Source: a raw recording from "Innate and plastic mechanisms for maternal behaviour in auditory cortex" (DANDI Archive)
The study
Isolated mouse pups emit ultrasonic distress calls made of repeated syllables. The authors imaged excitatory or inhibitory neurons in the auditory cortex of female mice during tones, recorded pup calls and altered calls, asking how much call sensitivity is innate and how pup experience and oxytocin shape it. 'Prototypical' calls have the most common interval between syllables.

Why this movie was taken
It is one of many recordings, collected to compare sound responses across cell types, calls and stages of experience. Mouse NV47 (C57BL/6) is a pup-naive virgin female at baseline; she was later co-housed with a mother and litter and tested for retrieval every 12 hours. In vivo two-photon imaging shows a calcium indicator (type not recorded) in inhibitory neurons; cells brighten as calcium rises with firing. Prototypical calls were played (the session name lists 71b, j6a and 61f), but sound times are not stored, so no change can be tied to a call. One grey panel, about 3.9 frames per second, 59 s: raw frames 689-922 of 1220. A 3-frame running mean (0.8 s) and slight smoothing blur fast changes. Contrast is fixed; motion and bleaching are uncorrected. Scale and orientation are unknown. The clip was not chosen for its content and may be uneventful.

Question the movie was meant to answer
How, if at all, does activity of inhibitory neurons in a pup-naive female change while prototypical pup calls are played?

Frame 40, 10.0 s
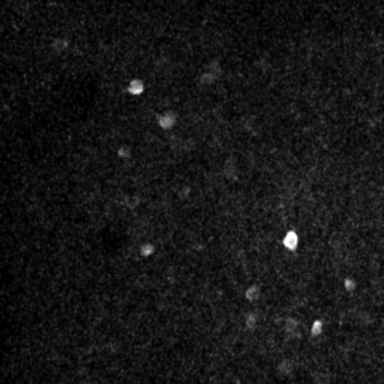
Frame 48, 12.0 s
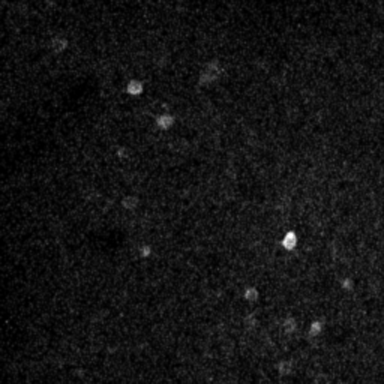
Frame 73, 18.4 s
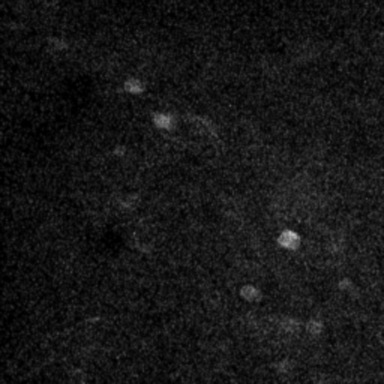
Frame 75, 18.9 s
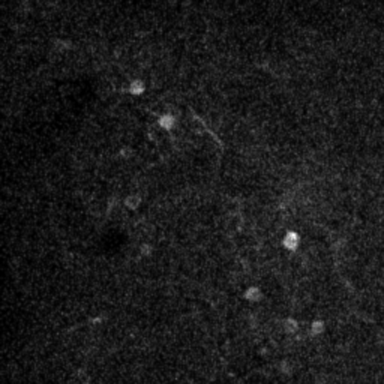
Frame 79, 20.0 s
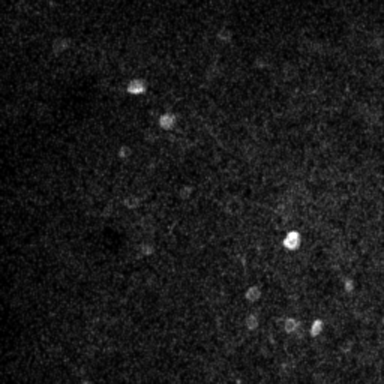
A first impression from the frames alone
The large glow waves fall near a 10 s grid, with one position empty and smaller rises about 4-5 s after each. Seen: the glow crests at about 9.0, 19.2, 39.5 and 49.9 s (near frames 36, 76, 155 and 196), so the intervals are about 10, 20 and 10 s. One wave is missing near 29.5 s. Smaller shared rises follow the large waves at about 13.6, 23, 44 and 54.4 s, each roughly 4-5 s later, and another comes at 4.6 s. Known: a response to regularly repeated sounds would produce such spacing, and slow fluctuations of arousal or cortical state can also recur over many seconds. Inference: the timing could carry the sound schedule that the file does not store, or an internal slow rhythm. There are only four large events and the grid was noticed after the fact, so chance spacing is a real possibility.

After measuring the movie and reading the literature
Ten-second glow waves fit a hidden sound schedule
A diffuse brightening of inhibitory nerve fibres in a mouse's hearing cortex recurs on a 10.24-second clock counted from the start of the recording, and the same clock appears in five of six movies examined, so the waves are most likely answers to scheduled sounds, although the sound times themselves are not stored.

What cannot be tested comes first: sound times, a silent control and the full recording are missing. That sounds cause the waves is therefore inferred from timing.

Inhibitory neurons fill the tissue between their cell bodies with fine processes, whose summed calcium signal looks like a diffuse glow. In this pup-naive female the glow surges in 4 of 5 ten-second slots, to about 1.4-1.5 times its median, and barely moves near 29 s. Filaments light up with the surges.

Four events in one clip prove little; the clip's strongest periodogram peak is even at 14.3 s. The decisive evidence is phase. Counted from the start of acquisition, the crests fall 4 or 5 raw frames after multiples of 40, or 10.24 s. The average wave of another mouse, applied without fitting, matches best at exactly that phase and period (r = 0.64, p about 0.001). In all, 5 of 6 movies, from 3 of 4 mice, follow this clock; one of the five is weak (rank 7 of 40 phases), NV106 peaks two frames later, and NV41 does not follow it. An internal rhythm would not know when the microscope started, so a trial schedule is the natural reading.

Processing is unlikely to create this. A 3-frame mean cannot make a 40-frame cycle, clips begin at unrelated frames, and none contains duplicated neighbours. Uniform light leak is excluded because the rise scales with tissue brightness. The near-constant ratio would suit a gain change, but cell bodies in the same slot change from almost nothing to more than double. Brain movement accompanies 2 of 4 waves here and none in NV33. Sound-triggered arousal remains untested.

The smaller rises 4-5 s later scatter widely in phase and are not a locked response. That half of the observation fails.

The weak slot may be a weak call. The session name lists three calls, and in mouse NV47 4 of 5 slots with the same remainder on division by three are weak, across three movies. Shuffling gives p = 0.001-0.003, or 0.003-0.016 after allowing for other cycle lengths. Against this, slot 17 responds normally, slot 14 follows a spontaneous rise, the cell bodies do not show it in the later movie, no movie is significant alone, and NV106 lacks it. It is a lead in one animal.

The source paper could not be opened, but call-evoked inhibitory activity is its stated subject. The nearest paper I opened found neurons responding similarly to all pup calls. What remains new is a recovered trial clock that helps align archive files without sound times, plus that one-mouse lead. Folding all 30 slots by threes in the full recording would decide it.

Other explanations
1. Internal slow rhythm: would not share its phase with recording start across 5 movies. About 2%.
2. Chance spacing: p about 0.001 at a phase set by another mouse. About 1%.
3. Trigger-locked light or gain artefact: uniform added light is excluded because the rise grows with local baseline. But the rise is a near-constant 0.28-0.36 of baseline in the main movie, which a gain change would also give, and the darkest spot rises too (scattered light or out-of-focus signal may explain this). Against gain: several somata stay near 0 while others double, filaments appear, and slot 20 lacks it. About 4%.
4. Movement, startle or arousal set off by the sound: 2 of 4 waves in this movie come with large shifts (2.2 and 1.8 px/frame, median 0.2), 2 of 4 do not; none of five NV33 slots shows large movement. No pupil, face or running data, so sound-triggered arousal is untested. About 8% as main cause, more as a contributor.
5. Empty slot is trial-to-trial failure, adaptation or state: only 1 such slot in this clip. About 45%.
6. Secondary rises are locked (offset response or half-cycle sound): about 10%.

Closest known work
Nearest opened: PMC5830453 (Tasaka 2018; passages read). Auditory cortex neurons respond to pup calls, and similarly to all pup calls. Same: pup-call responses in naive females and mothers. Differs: electrophysiology of Fos-tagged cells, not inhibitory neuropil. Left as new: only the recovered trial clock for these files, and a possible weak call in one mouse.
Source paper PMC7677212: not opened; abstract only through the record.
PMC11538960: passages read; two-photon responses to mouse vocalizations, neuropil subtracted as contamination.
PMC8387235: passages read; units aligned to played pup calls, 1 s call window; no 10 s schedule in those passages.
PMC13321355: passages read; brain-wide pup-call responses.
PMC9905016: abstract only; sound-evoked activity in visual cortex predicted by small body movements, which supports rival 4.

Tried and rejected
Free-period search: main movie has periodogram peaks at 5.0, 10.1 and 14.3 s; the largest is 14.3 s (0.22 against 0.20), so period alone does not settle it in one clip; 10.0-10.3 s appears in all five responding movies. Single-Fourier phases differ between movies (8.2, 38.9, 6.2, 7.6, 5.3) because of wave shape and spontaneous events; templates were used instead. Half-cycle second response: no consistent excess. Annulus-subtracted somata: step smallest in slot 20 (0.16 against 0.78-1.15) in this movie, but in rec_15981057 slot 8 is largest and in rec_15981052 slot 15 (0.20) is below slot 17 (0.23). Cycle lengths 2, 4, 5 and 6: not significant; 6 near (0.05-0.06). Naming the weak call: rejected, because whether sound 1 falls at frame 0 or 40 is unknown. NV41: a weak negative, as 7-frame averaging blurs a 2 s response and the signal is dim.

